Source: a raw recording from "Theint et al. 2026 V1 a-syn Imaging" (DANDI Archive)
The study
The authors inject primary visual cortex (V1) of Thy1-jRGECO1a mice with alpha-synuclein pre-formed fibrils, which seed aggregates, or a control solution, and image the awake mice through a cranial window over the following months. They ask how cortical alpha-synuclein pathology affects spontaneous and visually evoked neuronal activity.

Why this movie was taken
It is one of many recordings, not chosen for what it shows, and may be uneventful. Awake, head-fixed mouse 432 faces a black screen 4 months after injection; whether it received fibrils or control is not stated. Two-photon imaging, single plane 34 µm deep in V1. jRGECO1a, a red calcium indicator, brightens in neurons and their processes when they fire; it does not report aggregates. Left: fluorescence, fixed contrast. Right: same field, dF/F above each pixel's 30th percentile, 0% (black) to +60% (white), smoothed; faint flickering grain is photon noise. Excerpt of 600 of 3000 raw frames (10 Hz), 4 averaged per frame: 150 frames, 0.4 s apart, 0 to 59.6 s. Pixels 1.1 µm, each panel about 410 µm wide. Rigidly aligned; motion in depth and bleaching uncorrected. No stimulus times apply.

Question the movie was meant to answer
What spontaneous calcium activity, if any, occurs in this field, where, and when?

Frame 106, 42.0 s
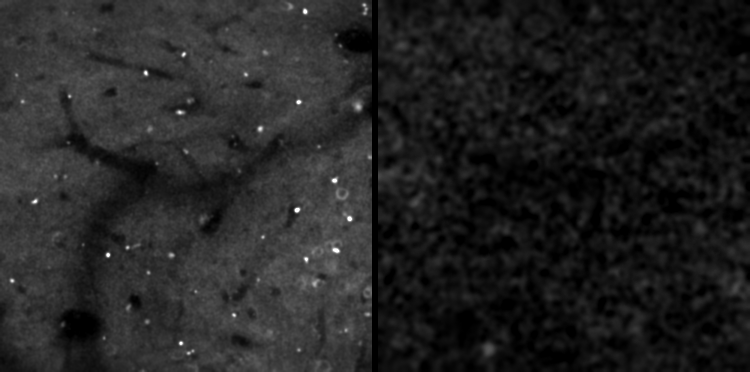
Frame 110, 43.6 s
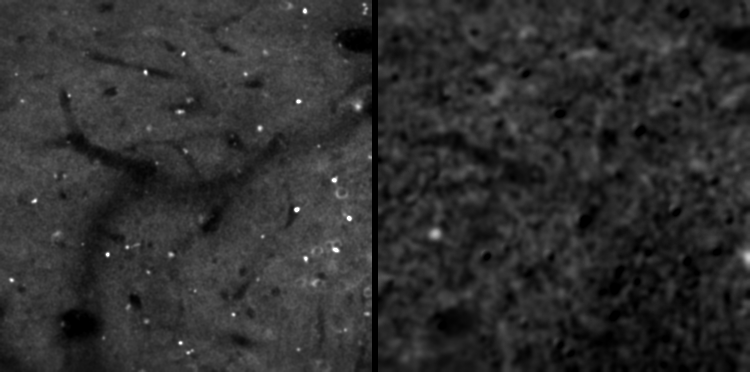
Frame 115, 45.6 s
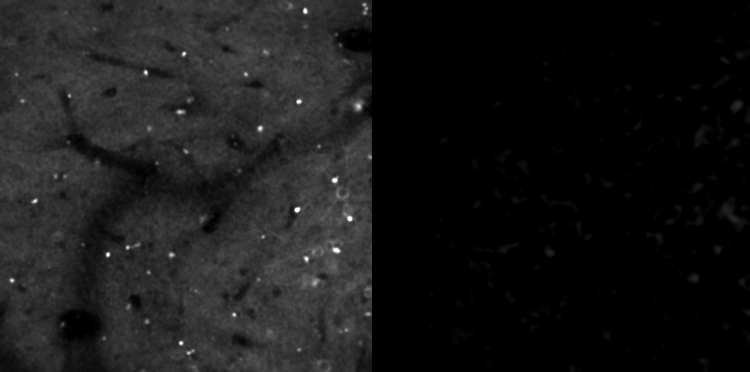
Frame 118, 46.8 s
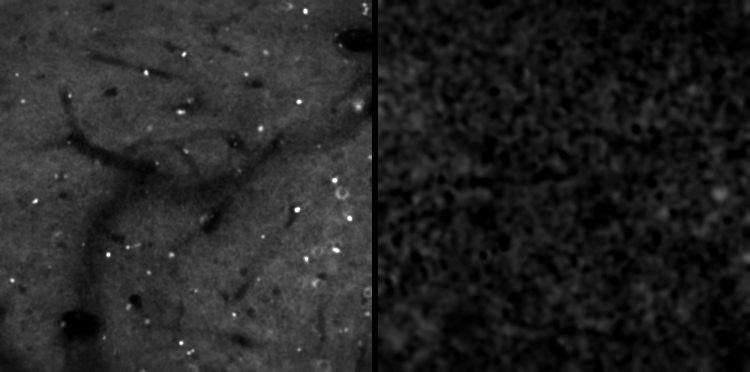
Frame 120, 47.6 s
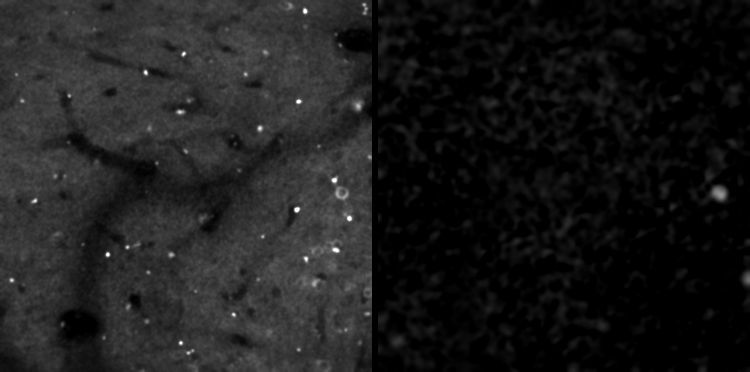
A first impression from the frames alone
The first cell gives a near-regular train of calcium peaks, about one every 0.8 s, with the last clear peak the largest. Seen in frames and notes: peaks at 46.0 (about 26%), 46.8 (about 20%), 47.6 (about 27%) and 48.4 s (about 37%), with dips between them at 46.4, 47.2 and 48.0 s and a faint glow again at 49.2 s. Elsewhere in the minute this cell's events are irregular and usually seconds apart. Inference: this could be a short bout of rhythmic bursting, driven intrinsically or by rhythmic input, that builds up. Caveat: peaks in alternate frames lie at the sampling limit of the 0.4 s averaged movie, so a faster rhythm could be aliased and the 0.8 s interval may not be real.

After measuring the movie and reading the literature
Four closely spaced calcium flashes in one neuron
One neuron near the brain surface of an awake mouse brightened four times in about three seconds, a real cluster of activity, but it happened once in one cell, at the movie's shortest resolvable spacing, and about as often as chance ordering predicts.

The test that would decide whether this is a rhythm, event timing in the raw 10 Hz recording over all 300 s, could not be run. What follows rests on one bout in one cell.

A ring-shaped neuron 34 µm below the surface of visual cortex in an awake mouse facing a black screen brightened four times between 46.0 and 48.4 s. After neuropil subtraction the peaks are 24, 16, 27 and 34%, with dips to 11, 3 and 17%. Noise for a region this size is about 2%, and no background region matched the alternation. In-plane motion is excluded, since simulated shifts change the cell by under 1%, and a neighbouring inactive ring cell does not follow. So the first reader's description of the trace is right. The second peak is weak: it rises only 6 points above the preceding dip, and a slightly stricter threshold loses it, although new activity in that frame is still required once calcium decay is allowed for. The size does not build up steadily, because the second peak is smaller than the first.

Rhythm is a different matter. The three intervals all equal the shortest spacing at which peaks can be separated after averaging to 0.4 s, so the averaging could itself make an uneven cluster look even. The cell's autocorrelation has no side peak at 0.8 s. A run of four occurs in 1 of 221 active cells across six movies, two others being from the same mouse; shuffling each cell's own activity predicts 1.04, and for runs of three or more predicts 12 against 7 seen. Against my reading, shuffling predicts only 1-2% for this particular cell, and a clock-like train would give the pattern far more often (39%) than a Poisson train (0.5%). Sub-frame timing does not settle it: intervals look even with a 0.55 s decay, the better fit, and uneven with 0.22 s. A much faster aliased rhythm is unlikely, since averaging removes about four fifths of it.

I conclude that this is a real, local cluster of spontaneous activity, most probably irregular firing seen at the limit of sampling. Its cause, the cell's type and its independence are untested; one active cell at the field edge shows small peaks in three of the same frames. The excerpt is 60 of 300 s, so repeats may have been missed. The source paper could not be read. The nearest paper opened describes the same indicator line with evoked responses, and layer 1 interneurons are known to fire irregularly or in bursts. The mouse's treatment is not stated, so nothing here bears on alpha-synuclein.

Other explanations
(1) A truly near-regular bout at about 1.2 Hz, intrinsic or input-driven: about 15%. The deciding test, inter-event intervals in the raw 10 Hz trace over 3000 frames, could not be run. For: the clock-like likelihood above; sub-frame fitting with a 0.55 s decay, the best-fitting of those tried, gives 0.80/0.88/0.84 s (CV 0.05). Against: a 0.22 s decay gives 0.64/1.00/0.84 s (CV 0.22), and this cell's frame-to-frame decay ratios vary from about 0.2 to 0.6, so the regularity depends on assumed kinetics; three intervals, no repeat. (2) Aliased faster rhythm near 3.75 Hz: about 2%. Four-frame averaging leaves about 21% of such a modulation. (3) Motion, brightness or neuropil artefact: about 2%; in-plane motion is excluded by simulation; depth motion is unlikely, since the inactive ring does not follow, but cannot be measured. (4) One slow plateau plus noise: about 1%; the 2.9% dip at 47.2 s lies between peaks of 16 and 27%, noise 2%. Input shared with a neighbour is not excluded: an active cell at the right edge shows small peaks in frames 116, 118 and 122 (7, 6 and 9%; r=0.45 over 10 frames). An effect of alpha-synuclein cannot be tested, as treatment is not stated.

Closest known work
Nearest opened: PMC6181368 (passages), Thy1-jRGECO1a mice in visual cortex. Same indicator line; half-decay 110-180 ms, so transients 0.8 s apart should separate; it analyses grating responses with a 1 Hz component. Differs: evoked, not a spontaneous train. What is left as new is only one spontaneous four-event cluster in one cell. PMC8643497 (opened, passages): two-photon calcium imaging at 10 Hz in awake mice with seeded alpha-synuclein reports higher transient frequency and amplitude in S1. Differs: GCaMP6s, 200-300 µm deep, striatal seeding; no rhythmic trains in the passages read. PMC10168018 (opened, passages): layer 1 interneurons include irregular, onset-bursting and square-wave-bursting types. A possible substrate, but from electrophysiology and models; this cell's type is unknown. PMC12894671 (abstract only): 5 Hz bouts in visual cortex of awake mice; population voltage, different frequency.

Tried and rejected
Motion: simulated shifts and correlation with the alignment trace, both negative. Neuropil or global brightness: subtraction leaves all peaks. Plateau plus noise: rejected by background rings. The first screen of the other movies missed the known case, so its zeros meant nothing. The second counted this cell 24 times because the displayed dF/F saturates, and admitted noise regions; its permutation null also predicted more runs than seen in four of five other movies, but fewer runs of three in the noisy one. The third merged duplicates and was given a permutation null with each cell's own autocorrelation. Sub-frame timing was inconclusive. Not run, because unavailable: raw 10 Hz data, the other 240 s, breathing and movement traces.

